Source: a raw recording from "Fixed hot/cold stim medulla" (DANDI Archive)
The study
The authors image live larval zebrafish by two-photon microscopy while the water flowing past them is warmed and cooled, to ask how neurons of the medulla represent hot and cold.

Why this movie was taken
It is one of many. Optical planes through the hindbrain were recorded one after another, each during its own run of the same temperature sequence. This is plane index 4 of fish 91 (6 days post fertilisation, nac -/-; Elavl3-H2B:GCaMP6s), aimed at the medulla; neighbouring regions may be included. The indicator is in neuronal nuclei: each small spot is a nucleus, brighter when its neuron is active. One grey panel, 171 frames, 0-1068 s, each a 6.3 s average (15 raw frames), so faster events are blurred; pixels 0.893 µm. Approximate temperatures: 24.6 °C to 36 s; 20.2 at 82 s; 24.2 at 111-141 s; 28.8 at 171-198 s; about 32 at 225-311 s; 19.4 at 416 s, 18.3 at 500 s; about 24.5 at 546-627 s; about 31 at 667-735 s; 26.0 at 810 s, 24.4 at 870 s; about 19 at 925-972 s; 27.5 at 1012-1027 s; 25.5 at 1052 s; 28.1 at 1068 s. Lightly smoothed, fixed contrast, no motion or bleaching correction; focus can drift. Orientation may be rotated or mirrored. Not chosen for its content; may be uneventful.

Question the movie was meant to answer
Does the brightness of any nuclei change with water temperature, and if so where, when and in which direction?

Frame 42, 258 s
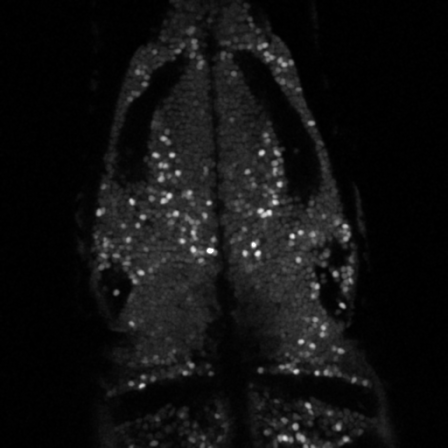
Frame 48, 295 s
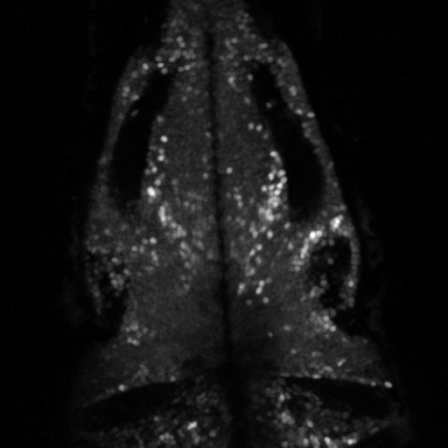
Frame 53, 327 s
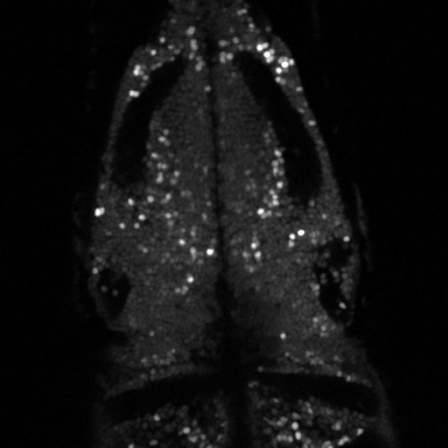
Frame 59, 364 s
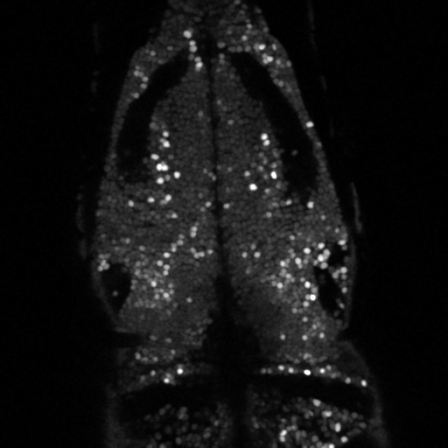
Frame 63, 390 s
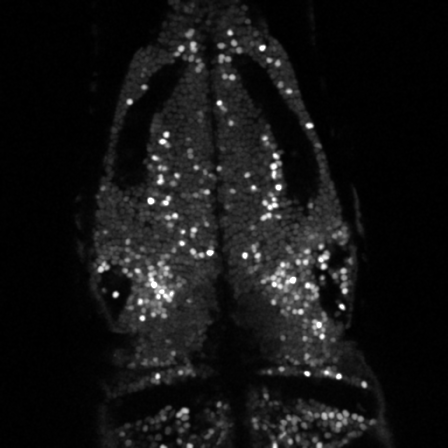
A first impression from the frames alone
Neurons at the same positions appear active in both sustained heat and sustained cold, and weaker in between. The notes treat the heat-active trio (258, 327, 735 s) and the cold-recruited paramedian cluster (390, 452, 942 s) as separate. Relative to the midline and neuropil, the trio's positions coincide with members of the cold cluster, also seen at 75 s. On the other side, several file cells and the midline-adjacent cell also match between 735 s and 390-427 s. At 823-854 s, in mild water, two of the trio are dim in a plane close to 735 s. They are not evident at 25 s. This would be U-shaped tuning to distance from a preferred temperature, or arousal/aversion, rather than a hot or cold line. Positional identity across planes is inference; overlapping neighbours at slightly different depths could mimic it.

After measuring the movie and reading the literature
A few hindbrain neurons fire in heat and cold
In one plane of one young zebrafish, three of eight checked spots near the hindbrain midline, each probably one neuron, were brighter in both hot and cold water than in mild water late in the run; whether temperature itself or the animal's behaviour causes this was not tested.

The question is whether single hindbrain neurons near the midline are active in both heat and cold, or whether a moving focal plane shows different cells at each extreme.

Three tests the strongest claim needs cannot be run here: identity in a calibrated z-stack, a tail recording, and following the same cells in other planes. A fourth, a plane-wide excess of double responders, came out negative.

The plane shifts with temperature. After alignment the reported spots coincide in heat and cold within 1.2 px, and 7 of 15 hot peaks in the region fall on cold peaks against 0.4 after small displacements. The positional match is real.

Brightness is more selective. Against late mild water at similar depth, 3 of 8 tracked spots (R1 in the trio; L3 and L5 in the file) are raised at least 1.5-fold in both heat and all three cold episodes. R3 misses narrowly and L2 in one cold episode. The third trio member is mainly a cold cell. The midline-adjacent cell mostly follows focus and is bright in mild water. Mild water is not uniformly quiet either: R1 and L2 are raised in the first 25 s, and several cells are more active at 24-26 °C while cooling from 32 °C. This is not a fixed U around one temperature, although activity persists on flat hot and cold plateaus.

Double responders are not a plane-wide class: 8 of 283 nuclei against 12.0 expected. In the paramedian box they are 5 of 27 (3.6 expected, not significant); outside, 3 of 256 (9.2 expected). The simplest reading is a local zone where hot and cold drives overlap, with most cells elsewhere responding to one. The box was drawn after the effect was seen, so the contrast needs another fish. Five other movies contain flagged double responders at roughly chance numbers, without the same group.

Processing could have produced part of this. The 6.3 s averaging hides swim bouts and blends moving planes; fixed contrast saturates the brightest cells; one optical plane cannot separate stacked nuclei. Hot frames are less well matched to mild frames than mild frames are to each other, looser matching weakens the effect, and hot and cold textures differ. Cause and mechanism are untested.

Neurons excited by both warming and cooling are known in mouse insular cortex (PMC9946826) and fly projection neurons (PMC10624821). Passages read in zebrafish work do not describe them (PMC10310322). The dataset record gives no results. What remains new is a possible larval-zebrafish hindbrain case resting on three spots.

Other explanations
1. FOCUS DRIFT. Main explanation for L1 (about 85%); contributes to L2 and L4, and partly to others because hot frames lie at or beyond the edge of the mild depth range. As full explanation for R1, L3 and L5: about 15%.

2. STACKED DIFFERENT CELLS, one hot and one cold. For: local hot-cold texture correlation is 0.3-0.7 against 0.8-0.93 hot-hot. Against: about 1 px coincidence at several sites. About 20%.

3. MOTOR OR AROUSAL SIGNAL. No tail record; 6.3 s averaging hides bouts. Weak frame-to-frame correlation (0.14 mild, 0.03 cold) argues against one tight shared drive but not slow arousal. About 30%; compatible with single-cell identity.

4. RATE OF CHANGE OR ADAPTATION. For: activity at 24-26 °C is higher while cooling from 32 °C. Against as sole cause: cells are bright on flat 31-32 °C and cold plateaus. Contributes; sole cause about 10%.

5. DEDICATED U-SHAPED set-point code. Not excluded for single cells, but no significant enrichment in the plane or box. About 12%.

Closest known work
Nearest overall: PMC9946826 (mouse posterior insular cortex; passages opened). Same: two-photon imaging with cool-only, warm-only and cool-and-warm neurons intermingled. Differs: mouse cortex, brief skin stimuli.

PMC10624821 (Drosophila; passages opened). Same: broadly tuned projection neurons excited by heating and cooling. Differs: ON transients tracking rate of change, largely independent of absolute temperature.

PMC10310322 (larval zebrafish, MINE; passages opened). Same animal and sense; heating, cooling, rate and absolute-temperature clusters, and nonlinear stimulus neurons medially in rhombomeres 1-2. Differs: the passages read do not describe neurons active at both extremes.

PMC12151342 (larval zebrafish; passages opened). Same: neurons mixing thermal and motor signals. Differs: behaviour and models, narrower range.

Left as new: only a possible larval-zebrafish hindbrain example, from three spots in one plane of one fish.

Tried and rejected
Plane-wide excess of double responders: not found with loose matching (13 seen, 13.0 expected), in the ROI tests (p = 0.13-0.62 whole plane, 0.41-0.80 in the box) or at matched depth (8 seen, 12.0 expected). Loosely matched ratios made L1 look mildly U-like in the heat and were dropped. Looser depth limits weaken the hot effect, strongly for L5. Fluctuation correlations gave no evidence of a common motor drive. First registration attempt failed on a library argument and was replaced. The depth proxy is relative and uncalibrated.

